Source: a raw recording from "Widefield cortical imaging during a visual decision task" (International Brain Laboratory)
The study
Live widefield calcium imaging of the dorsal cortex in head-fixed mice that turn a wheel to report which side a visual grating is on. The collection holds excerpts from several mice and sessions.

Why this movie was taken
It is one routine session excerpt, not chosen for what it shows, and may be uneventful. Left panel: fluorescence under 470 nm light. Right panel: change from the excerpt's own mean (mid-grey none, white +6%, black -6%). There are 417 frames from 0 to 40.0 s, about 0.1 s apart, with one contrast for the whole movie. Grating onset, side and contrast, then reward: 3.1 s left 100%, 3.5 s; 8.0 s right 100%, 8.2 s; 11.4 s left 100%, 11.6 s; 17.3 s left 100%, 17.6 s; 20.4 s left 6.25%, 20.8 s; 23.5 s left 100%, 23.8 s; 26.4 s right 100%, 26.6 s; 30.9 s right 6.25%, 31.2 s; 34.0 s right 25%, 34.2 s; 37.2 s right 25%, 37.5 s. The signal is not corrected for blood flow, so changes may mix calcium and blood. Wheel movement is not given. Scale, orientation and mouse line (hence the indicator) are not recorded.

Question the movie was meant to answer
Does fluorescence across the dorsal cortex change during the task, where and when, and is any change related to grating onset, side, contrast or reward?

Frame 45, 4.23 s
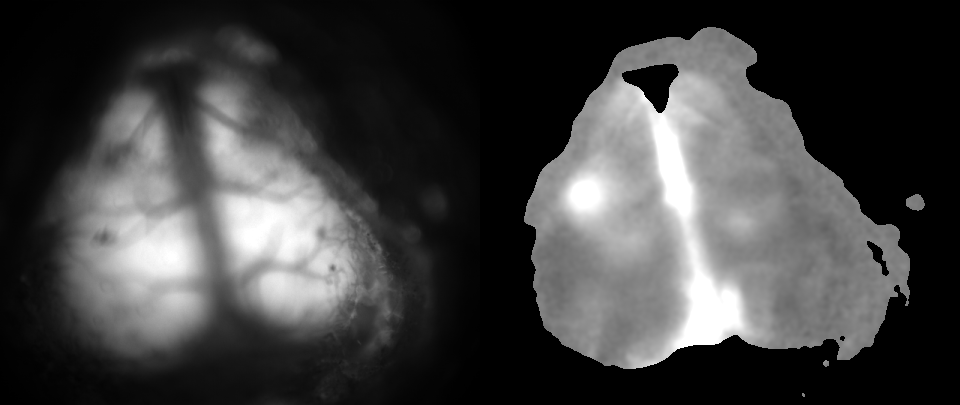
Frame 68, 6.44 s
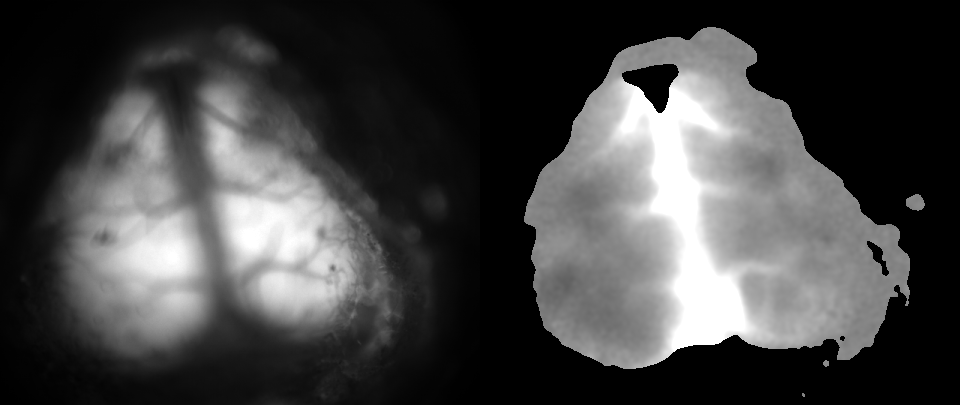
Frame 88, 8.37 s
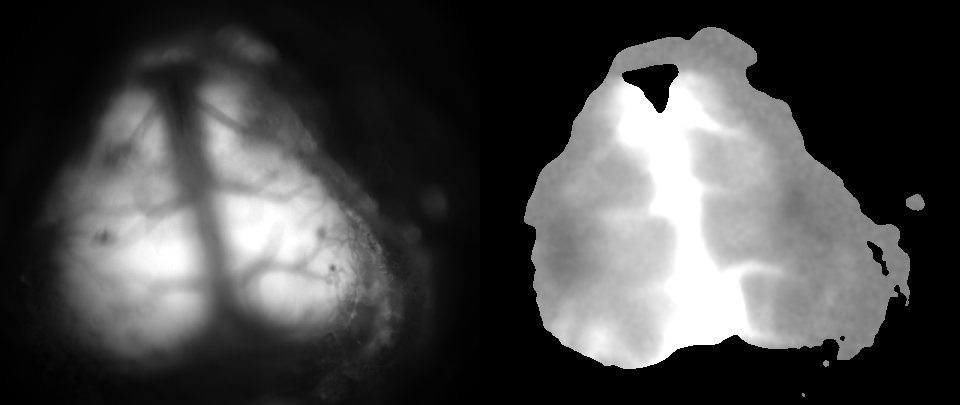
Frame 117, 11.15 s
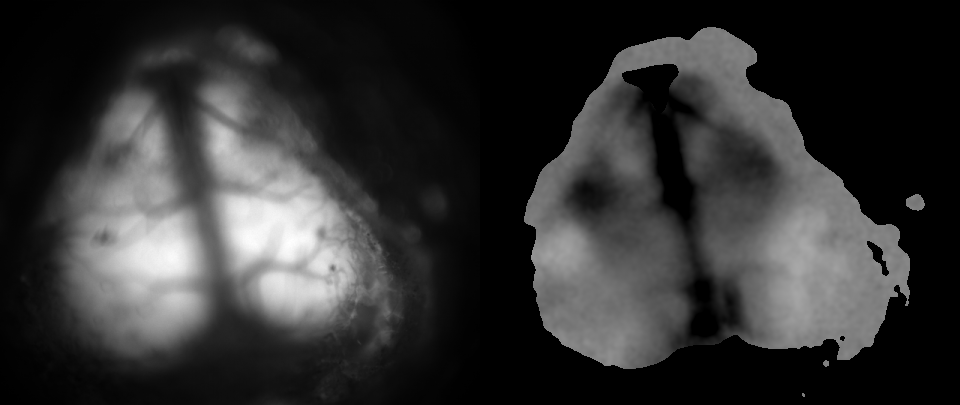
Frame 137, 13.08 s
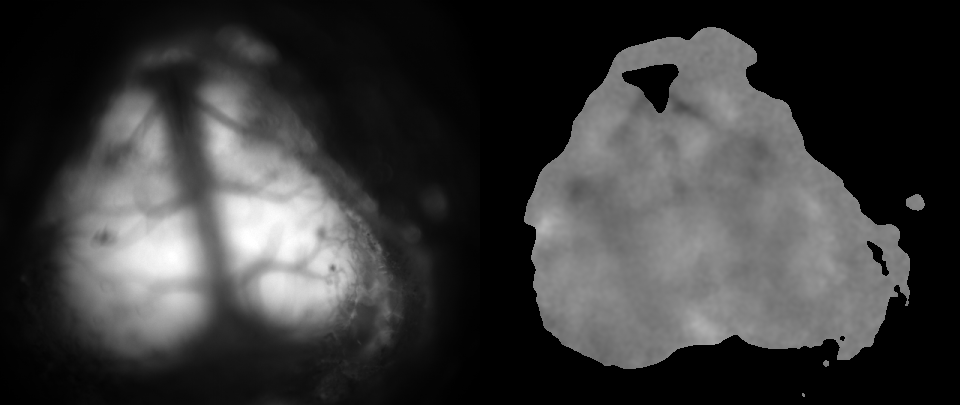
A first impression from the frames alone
Sinus brightening behaves like a switch with a long plateau only after reward. The kymograph shows abrupt starts and ends: a bright phase of about 0.9-1.4 s on each rewarded trial, against 0.1-0.8 s outside trials. My cross-session comparison in the summary found shorter phases on most error trials. Ordinary functional hyperaemia is slower and should darken this channel. Licking, swallowing or breathing posture may change venous pressure or brain depth and hold it, making the sinus an accidental behavioural sensor and a serious contaminant of uncorrected fluorescence.

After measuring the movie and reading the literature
Midline vein stays bright longer after rewarded responses
In one mouse, the region of the large midline brain vein brightens around each response and usually stays bright longer when the response is rewarded, but the switch-like flat top is a display cut-off, and the cause (licking, blood or stray light) was not measured.

First, what could not be tested: there are no lick, wheel, face or reflectance data, and the main movie has no error trials. Licking and venous pressure remain inference.

The region of the sagittal sinus brightens on 10 of 10 main trials. It does not behave like a switch with a plateau. The right panel and kymograph stop at +6%; in the unclipped left panel the signal reaches 11-18% and decays unevenly, spending 0.29 s above 90% of its maximum and about 1.0 s above half. The fast start is real; the flat top and abrupt end are the display.

The outcome dependence survives more narrowly. In two other sessions of this mouse, 6 of 7 error trials are shorter than all 15 rewarded trials (0.10-0.29 s against 0.38-1.63 s), and each session separates by itself (exact p=0.004 and 0.018). The seventh error, followed by an unrewarded burst, reaches 0.87 s, as does one of four off-trial events in the main movie. Thus 'only after reward' fails. Initial peaks do not differ detectably, so the first rise belongs to the response rather than to reward. Errors were all low contrast, and only two rewarded trials match them, so contrast is not separated from outcome.

What is the light? In grey levels the sinus rises more than flanking cortex in 32 of 32 trials of this mouse, which even stray light cannot explain. But the flank rises by about two thirds as much, and it too lasts longer after reward. The signal is probably a mixture: less absorbing blood plus calcium light from cortex. Half-depth sinus width does not narrow, so constriction is not shown. Defocus looks minor: fixed edge texture loses at most 1.6% in this mouse, against at least 13% for a one-pixel blur, although the loss does correlate. Slight shifts of 0.1-0.2 px accompany it.

Across five further movies, the response-locked rise is in three (two mice), and the sinus-specific outcome difference in two (one mouse). FD_24 lasts longer after reward, but its flank exceeds its sinus then. FD_36 and FD_28 do not show the effect.

The nearest paper I opened, PMC11931294, reports a rapid hemoglobin fall in large veins draining to the sagittal sinus at locomotion onset. What is left as new is an outcome-dependent duration in one mouse. The modest practical point is that uncorrected fluorescence near the midline carries a response-related signal that differs with outcome. Lick records and the 405 nm channel would decide its cause.

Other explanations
1. Display clipping: accounts for shape (about 97%), not for rise or outcome difference, which are in the unclipped panel.
2. Stray or out-of-focus calcium light: could supply up to about two thirds of the grey-level rise (27), and the flank shows the outcome difference too. It does not supply all: sinus exceeds flank in 32 of 32 FD_21 trials, and the later excess is +6.3 and +3.2 grey levels after reward against -2.5 and -1.0 after error (27). Unevenly spread stray light is not excluded. About 30% as the main contributor.
3. Axial displacement or defocus: detail contrast over the central window falls with sinus brightness (r=-0.95), and shifts of 0.1-0.2 px follow it (r 0.82-0.86) (18). New test: fixed edge texture loses only 0.5-1.6% in bright frames in FD_21, against 13-23% for a 1 px blur control (27). The loss is small but consistently correlated (r -0.48 to -0.67), so slight defocus may exist; about 10% as main cause. Displacement without blur is untested.
4. Contrast or trial mix instead of outcome: errors are low contrast, rewarded trials mostly high; matched numbers too few (27). About 15%.
5. Reward-related arousal instead of licking: about 20%, untested.
6. Illumination flicker: background changes by about 0.05 of 4.2 grey levels (8); under 3%.
7. Ordinary hyperaemia: slower and opposite in sign; under 3% for the rise.

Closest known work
Nearest, opened: PMC11931294 (Eyre 2025). In awake mice locomotion causes a fast early fall in total hemoglobin in large veins draining to the sagittal sinus and in meningeal veins; the fall in draining veins does not follow locomotion size; compression by raised ICP is offered, unmeasured. Same: fast venous change at movement. Differs: reflectance spectroscopy, treadmill, no sinus fluorescence, reward or decision. Left as new: duration differing with trial outcome, in one mouse.
PMC4181491 (Gao & Drew abstract 2014), opened (20): most dural vessels constrict during locomotion (29 vessels in 11 mice, -11.2%), 8 unresponsive, 3 dilate. No reward or sinus.
PMC4764666 (Gao & Drew 2016): tried, not in the collection (24); known only through PMC11931294.
PMC12119086 (12) and PMC8802326 (13): not opened, abstracts only; hemodynamic contamination of fluorescence, and body and face motion as drivers of hemodynamic signals.

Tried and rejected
Could the preparation of the data have made it? Display scaling made the plateau and sharp ends (8, 23). dF/F against a mean makes the dim sinus look several times more active than cortex; in grey levels it is about 1.5 times (27). Averaging over the ROI does not create the time course. Each movie is a 40 s excerpt, with few errors (0, 5 and 2 in FD_21), and its mean is set by the excerpt; pre-grating baselines reduce that.
Duplicate frames: none in the five comparison movies (9); not checked in main. Left-panel sinus not saturated (72-94 of 255; 8). Lateral motion at most about 0.2 px (18). Defocus: see rivals (27). Flicker too small (8).
Reward as trigger of the initial rise: rejected, all 7 FD_21 errors have an early peak of 11.6-21.2 points (14, 18); FD_24 onset precedes feedback in 10 of 11 trials (23).
Stimulus locking: onset delay grows with response time (rho 0.54, n=32; FD_24 0.70, n=11), but delay relative to feedback also varies with it in FD_21 (rho -0.52; 23), so it follows neither exactly.
Correction to my first report: it called the grey-level rise similar in sinus and flank; it is larger in sinus.
Limits: trials are not independent; p values unadjusted; ROIs and 30% and 50% thresholds chosen by me.

